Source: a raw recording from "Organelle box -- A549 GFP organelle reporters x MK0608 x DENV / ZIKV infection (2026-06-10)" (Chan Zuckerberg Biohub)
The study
Live human A549 lung adenocarcinoma cells carrying one GFP organelle marker and one mCherry virus reporter are filmed with or without dengue or Zika virus, and with the replication inhibitor MK-0608 or its solvent DMSO.

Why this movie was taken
It is one of 16 fields of the Zika virus plus DMSO (vehicle) condition, well C5; companion wells are uninfected and/or given 30 µM MK-0608. Fields of one well may overlap. Top left: GFP-TOMM20, mitochondrial outer membrane. Top right: label-free phase, one plane. Bottom left: mCherry pAL17, a ZIKV translocation sensor; from general knowledge, not the record, such sensors are anchored in the endoplasmic reticulum and are designed to enter the nucleus once cut by the viral protease. Bottom right: merge, GFP green, mCherry magenta. Spinning-disk confocal; 0.352 µm per pixel. Four frames at 0, 6, 12 and 18 h after the first; filming began a few hours after virus addition, exact delay and dose not given. GFP is a maximum projection that may miss some cell depth. Gamma 0.7, fixed contrast, bright parts can saturate; bleaching, drift and focus are uncorrected. Cells may move, divide or detach unseen between frames.

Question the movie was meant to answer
Do the sensor's location, the mitochondria and the cells' appearance change over 18 h in this condition, and if so in which cells and when?

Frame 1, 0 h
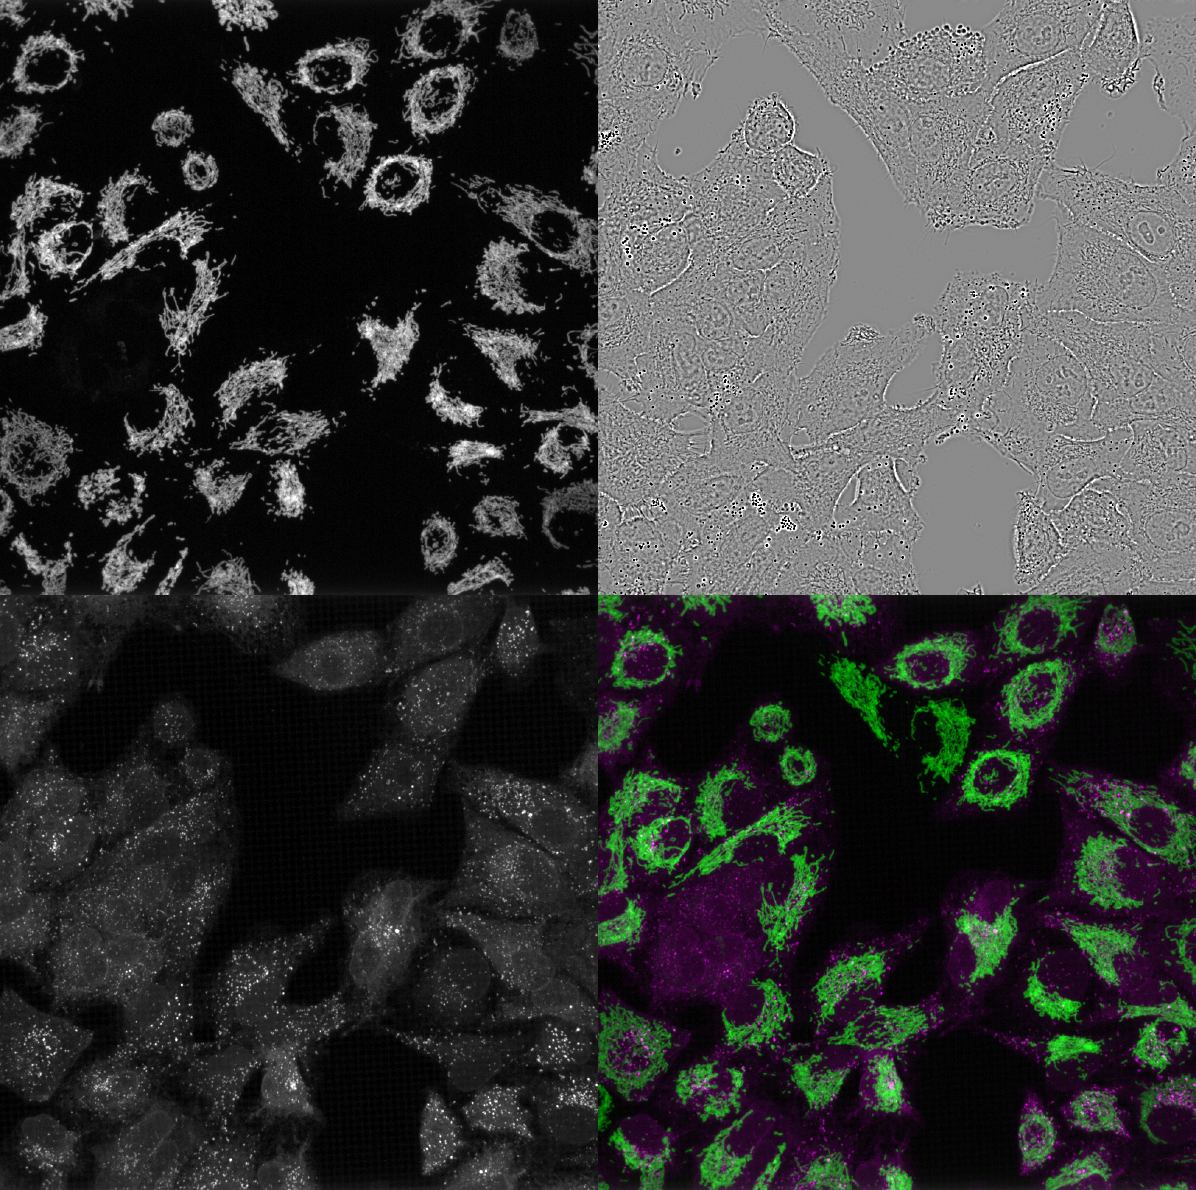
These are A549 lung epithelial cells, a permissive host for Zika virus, which translates its genome as one polyprotein at the endoplasmic reticulum and uses its NS2B-NS3 protease to help cut it up. The pAL17 sensor exploits that step: probably tethered to the ER until the protease frees it, its mCherry should then collect in the nucleus. GFP-TOMM20 marks the mitochondrial outer membrane, so the same cells can report whether infection also remodels the network that supplies ATP and hosts MAVS antiviral signalling. DMSO leaves replication unblocked.

At this point the cells look largely healthy and show no clear sensor activation. They lie flat in islands with open gaps and visible nucleoli, and only a few compact, rounder cells sit at island edges. Most mitochondria form filamentous networks that ring or cap the nucleus, though one lower-left cell has shorter, clumped ones. The sensor is mostly a dim cytoplasmic haze with bright puncta, perhaps mCherry surviving in lysosomes or aggregates, and no nucleus clearly outshines its cytoplasm. Expression varies: a broad patch holding at least four nuclei carries sensor but almost no GFP, while two cells in the upper island have GFP and little sensor, so they report poorly. A quiet sensor does not exclude early infection.

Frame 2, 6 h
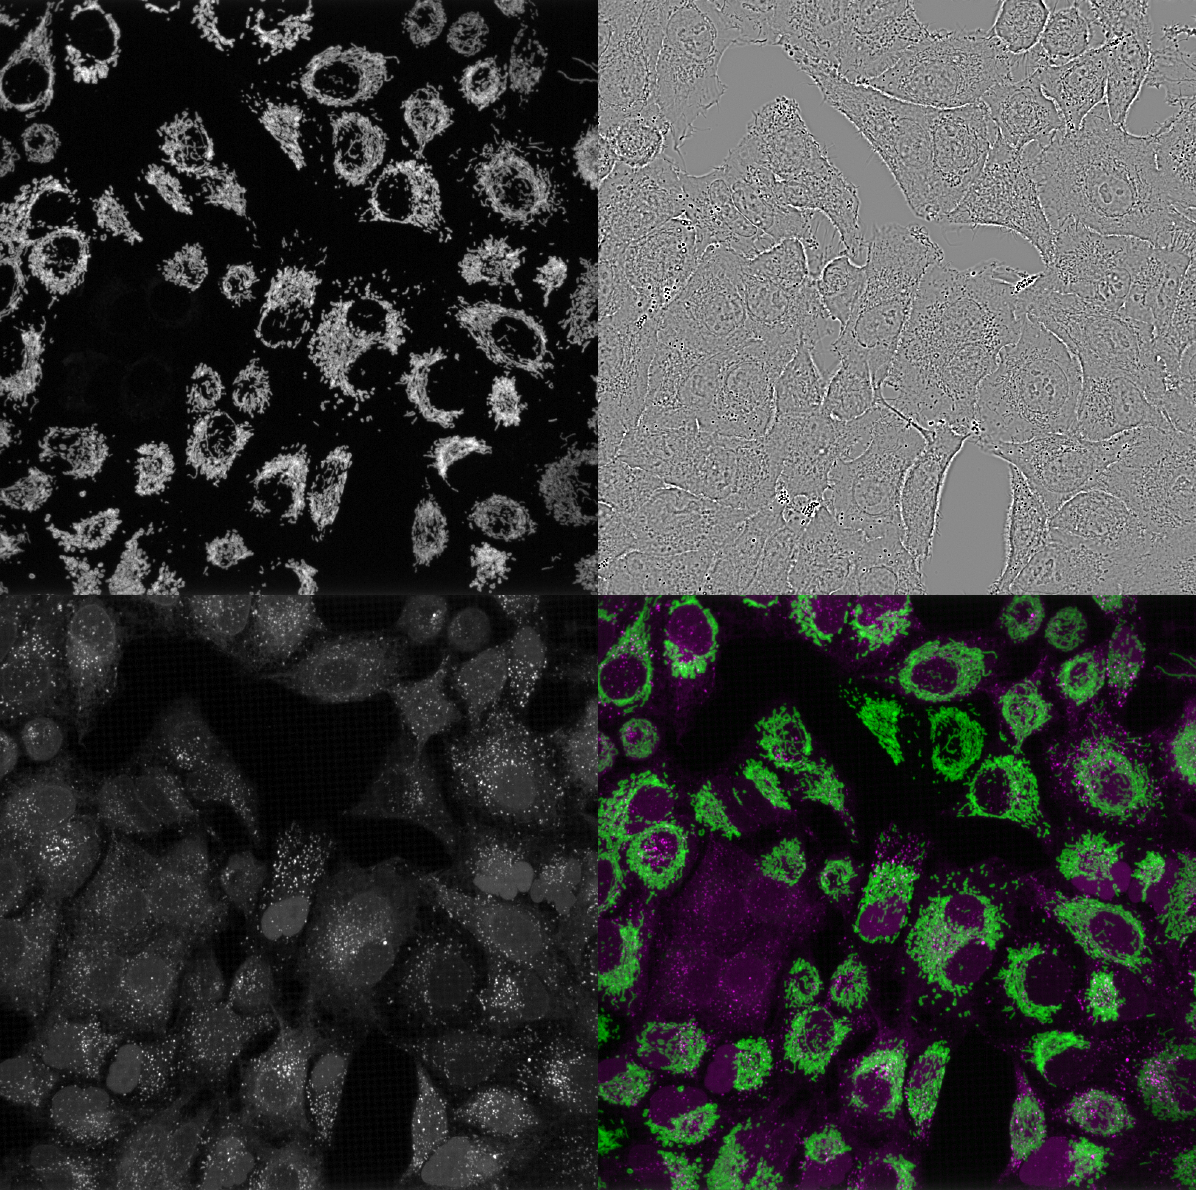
The Zika protease now appears active in a subset of cells: mCherry fills smooth-textured nuclei that outshine the surrounding cytoplasm, as expected if cleavage has released the sensor from the ER. The clearest is a cell in the former central gap, whose bright nucleus is more than twice as bright as its cytoplasm and fits the space its mitochondria leave free; others lie along the lower and right sides. Two neighbours on the right already have bright nuclei that are lobed rather than oval, and each packs its mitochondria against the nucleus. Neighbours with dim nuclei may be uninfected, at an earlier stage or poor reporters. Puncta persist even in positive cells, so that mCherry is probably not available for release.

Mitochondria have so far shortened only modestly across the field: most cells keep networks, while some, notably along the lower left, hold rods, dots and small rings. Two uninfected fields show little or no shortening over the same hours, but the difference here is too small to assign to infection; crowding, medium or light stress could contribute. Flaviviruses elsewhere have been reported to fragment or elongate mitochondria (PMC7785723).

The cells remain mostly flat and have more than halved the bare area, from about 14% to 6% of the field, by spreading, migration and probably division, so protease activity precedes any obvious widespread cell damage.

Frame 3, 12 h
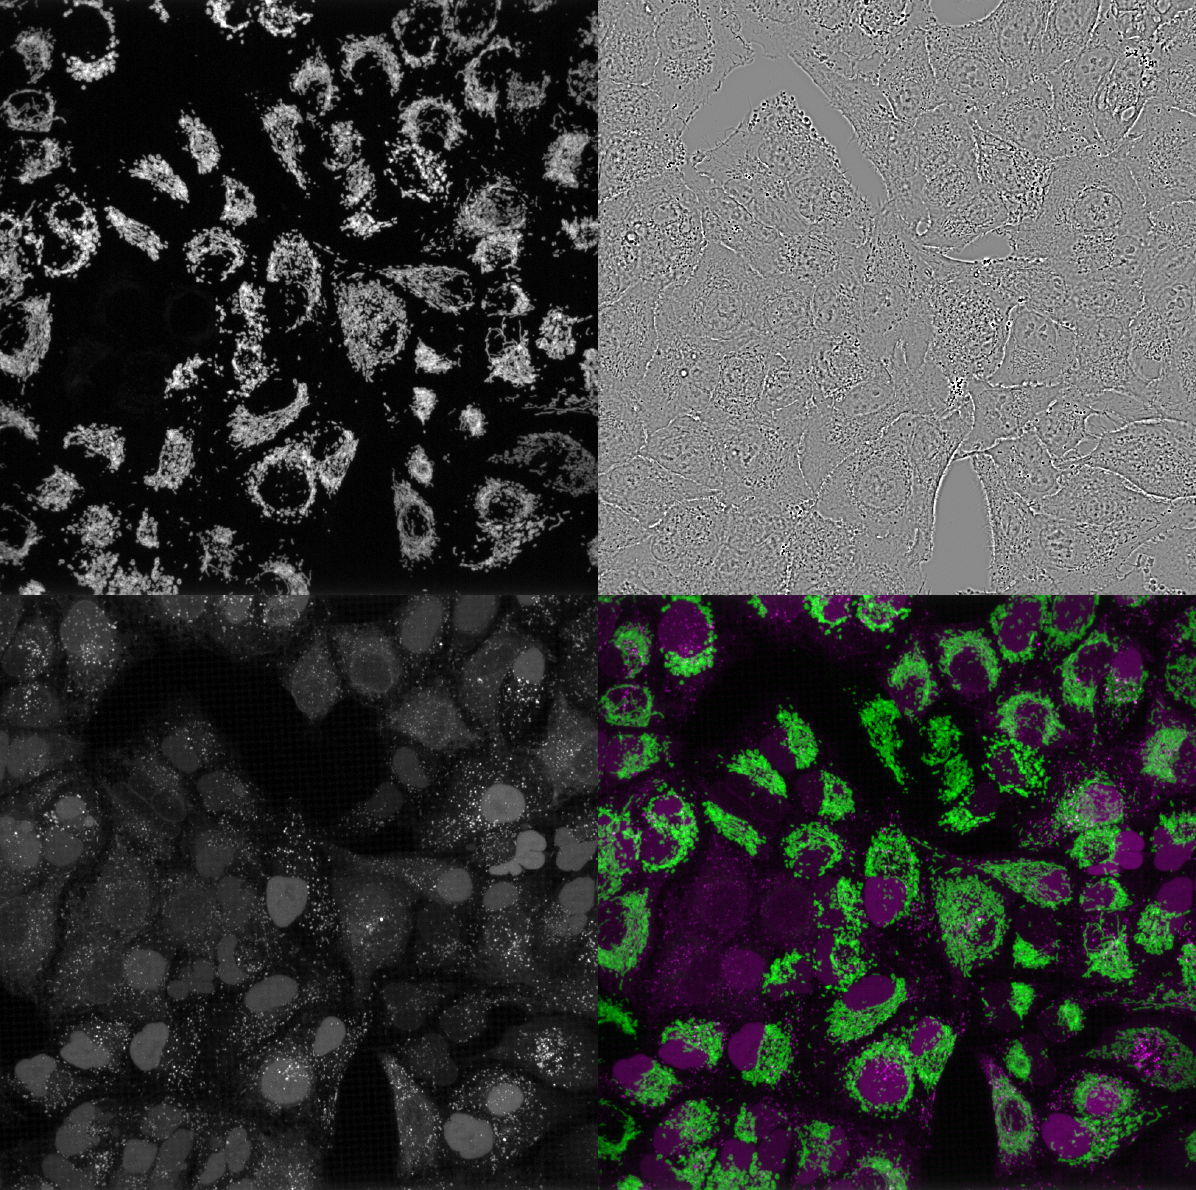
Zika protease activity has probably spread through much of the layer: mCherry-filled nuclei, few at 6 h, are now common along the lower left, right and top. One lies in the GFP-poor patch, whose other nuclei stay dim. This fits the sensor being cut in more cells as viral protein accumulates; first-round infections maturing at different rates and new infections could both contribute. The large granular cell at the centre keeps its sensor mostly in the cytoplasm. Some positive nuclei are strongly misshapen: on the right, one lobed nucleus bends around its cell's compact mitochondria, as if something beside it were displacing both.

Mitochondria now shorten clearly: unbroken stretches are about a sixth shorter than at 6 h, and some cells hold thick, separate dots that suggest swelling as well as fission. Uninfected fields change far less over these hours, so infection probably contributes. The link to protease activity is still loose cell by cell: that central cell has dotted mitochondria without a bright nucleus, while its neighbour has a positive nucleus and long filaments. Crowding or stress could therefore add to the effect.

Most cells are still flat and joined, and the gaps keep narrowing. Sensor-positive cells thus tolerate hours of probable protease activity without obvious mass rounding or detachment.

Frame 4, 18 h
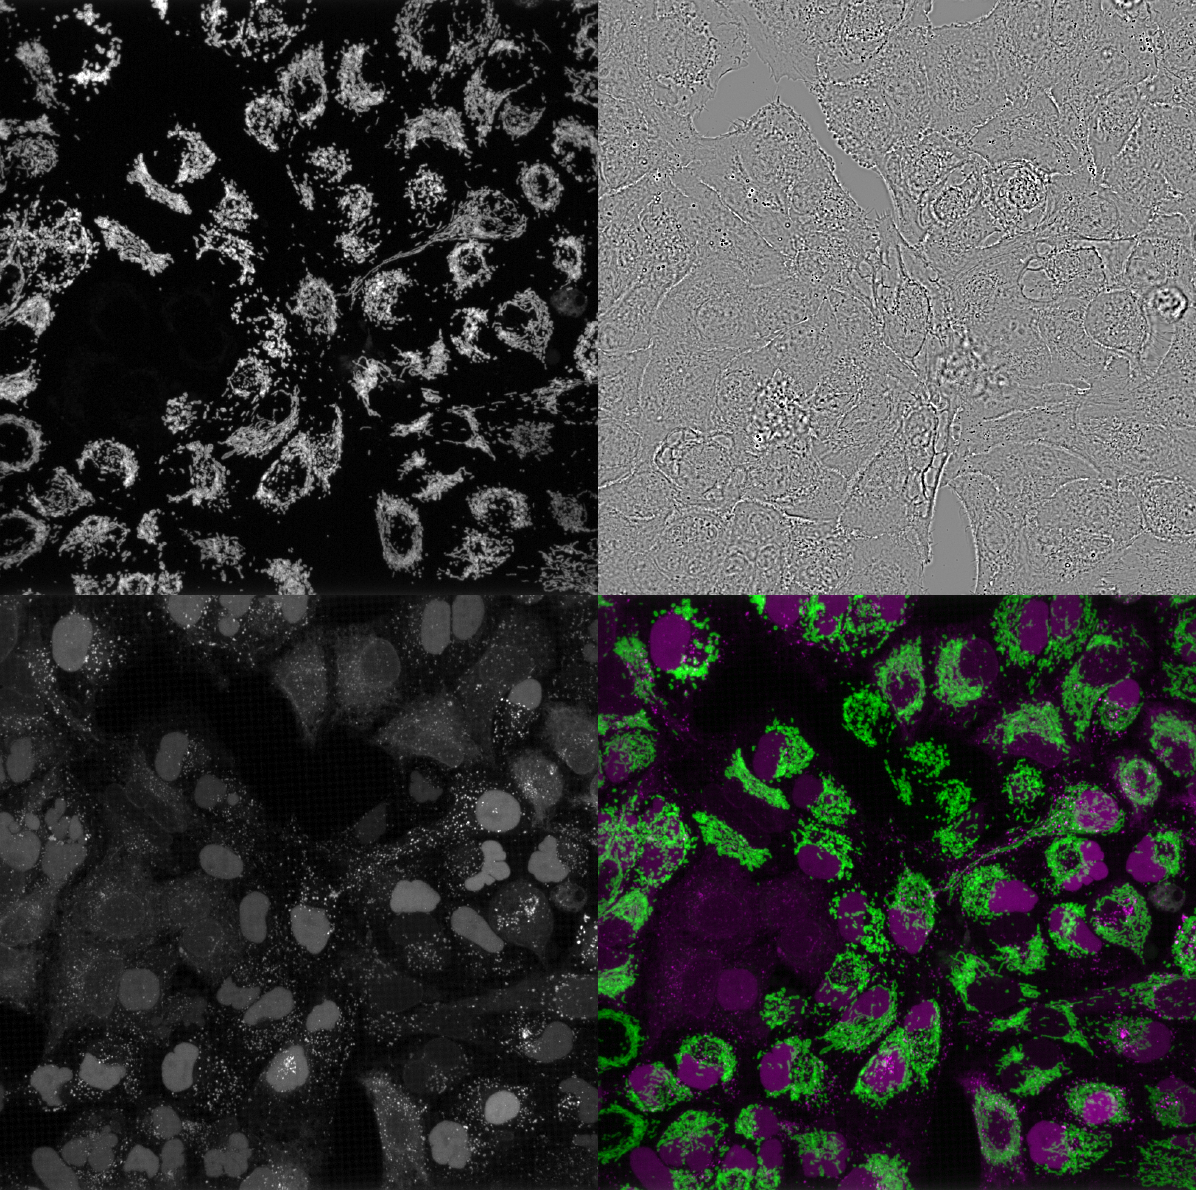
Zika protease activity probably now extends to most reporting cells: more mCherry-filled nuclei appear through the centre and right and those already positive stand out further from their dimming cytoplasm, although some cells in the upper middle and one beside the lower gap still hold the sensor in the cytoplasm. Several positive nuclei remain or become deeply notched or lobed, and on the right one still curves around a hollow ring of mitochondria. Zika gathers ER into a toroidal replication compartment beside the nucleus in other human cells (PMC13517270), which could displace both, but no marker here shows it.

The first convincing signs of cell loss also appear. Coarse granular material lies where the large central cell sat, so that cell may have died, or moved and left another's remains. A second, similar clump covers a small cell at the edge of the GFP-poor patch, where lobed nuclear mCherry at 12 h is now faint and blurred; that cell is probably dying. A small refractile sphere at the right has diffuse GFP, probably a dying cell or fragment. In the upper island, a weak reporter whose mitochondria were already thick dots has rounded up, and its neighbour looks raised too. Rounding alone could also be division or loosened adhesion. Most cells remain attached and gaps keep narrowing.

Mitochondria have not simply kept fragmenting: their average length is little changed since 12 h, and a sensor-positive cell sends long filaments down an extended process. Protease activity therefore does not dictate one mitochondrial shape.

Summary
Zika virus translates its genome at the endoplasmic reticulum as a polyprotein that its NS2B-NS3 protease helps cut. The pAL17 sensor, presumably anchored there, should release mCherry into the nucleus once cleaved. At 0 h the A549 cells lay flat in islands, with mostly filamentous mitochondria and cytoplasmic sensor. By 6 h a subset had mCherry-filled nuclei, implying active protease. The largest rise came between 6 and 12 h, and positive nuclei were probably present in most reporting cells at 18 h, although slower first-round infections and new infections cannot be separated. Surrounding cytoplasm dimmed as nuclei filled while total mCherry per cell area hardly changed, which fits relocation better than increased expression.

Mitochondria shortened modestly by 6 h and clearly by 12 h, then changed little on average; some sensor-positive cells kept long filaments at 18 h. The layer closed its gaps from about 14% to 2% of the field through spreading, migration and probably division. Two granular clumps, a refractile sphere and rounded cells at 18 h suggest limited death, well after protease activity began.

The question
The movie answers largely for the sensor and partly for the rest. Sensor location clearly changes: no nucleus clearly stands out at 0 h, a subset does at 6 h, and many do at 12 and 18 h, while some upper-middle cells and one beside the lower gap remain cytoplasmic. Two uninfected DMSO fields and one uninfected MK-0608 field show no comparable wave of filled nuclei, so the relocation is probably due to Zika. In one infected MK-0608 field it is delayed rather than absent, becoming common only by 18 h. Mitochondria shorten mainly between 6 and 12 h, more than in those uninfected fields, but unevenly and without matching sensor state cell by cell. Cell appearance changes through gap closure, which uninfected cells also show, lobed nuclei from 6 h, and local debris and rounding at 18 h; uninfected fields also contain rounded cells, so death cannot be assigned to the virus. Only a few fields were compared, six-hour gaps prevent exact onset times and make many cells hard to follow, and cells with little sensor cannot be scored reliably.

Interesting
1. Positive nuclei are lobed in two neighbours at 6 h, and deeply notched ones are seen at 12 and 18 h, one around a mitochondrial ring. Viral replication compartments, which form beside the nucleus in other human cells (PMC13517270), or a reorganized cytoskeleton may press on them; division errors could also produce lobes. The shapes are clear, the cause uncertain. Staining dsRNA, NS3, lamin and vimentin, alongside uninfected controls, would test this.

2. In the GFP-poor patch, most nuclei stay dim through 18 h while one, already the brightest at 6 h, becomes clearly positive by 12 h. These cells may be related and less susceptible, or simply weak reporters. I am confident of the contrast, not of resistance. NS3 or viral RNA staining would distinguish these, and sensor cleavage could be checked by blot in sorted GFP-low cells.

3. One sensor-positive cell at 18 h extends long mitochondria down a process while others hold dots. Infection stage, cell shape or microtubule organization could set mitochondrial form. The difference is clear, its cause a guess. Imaging every few minutes with a microtubule label, plus DRP1 perturbation, would test it.

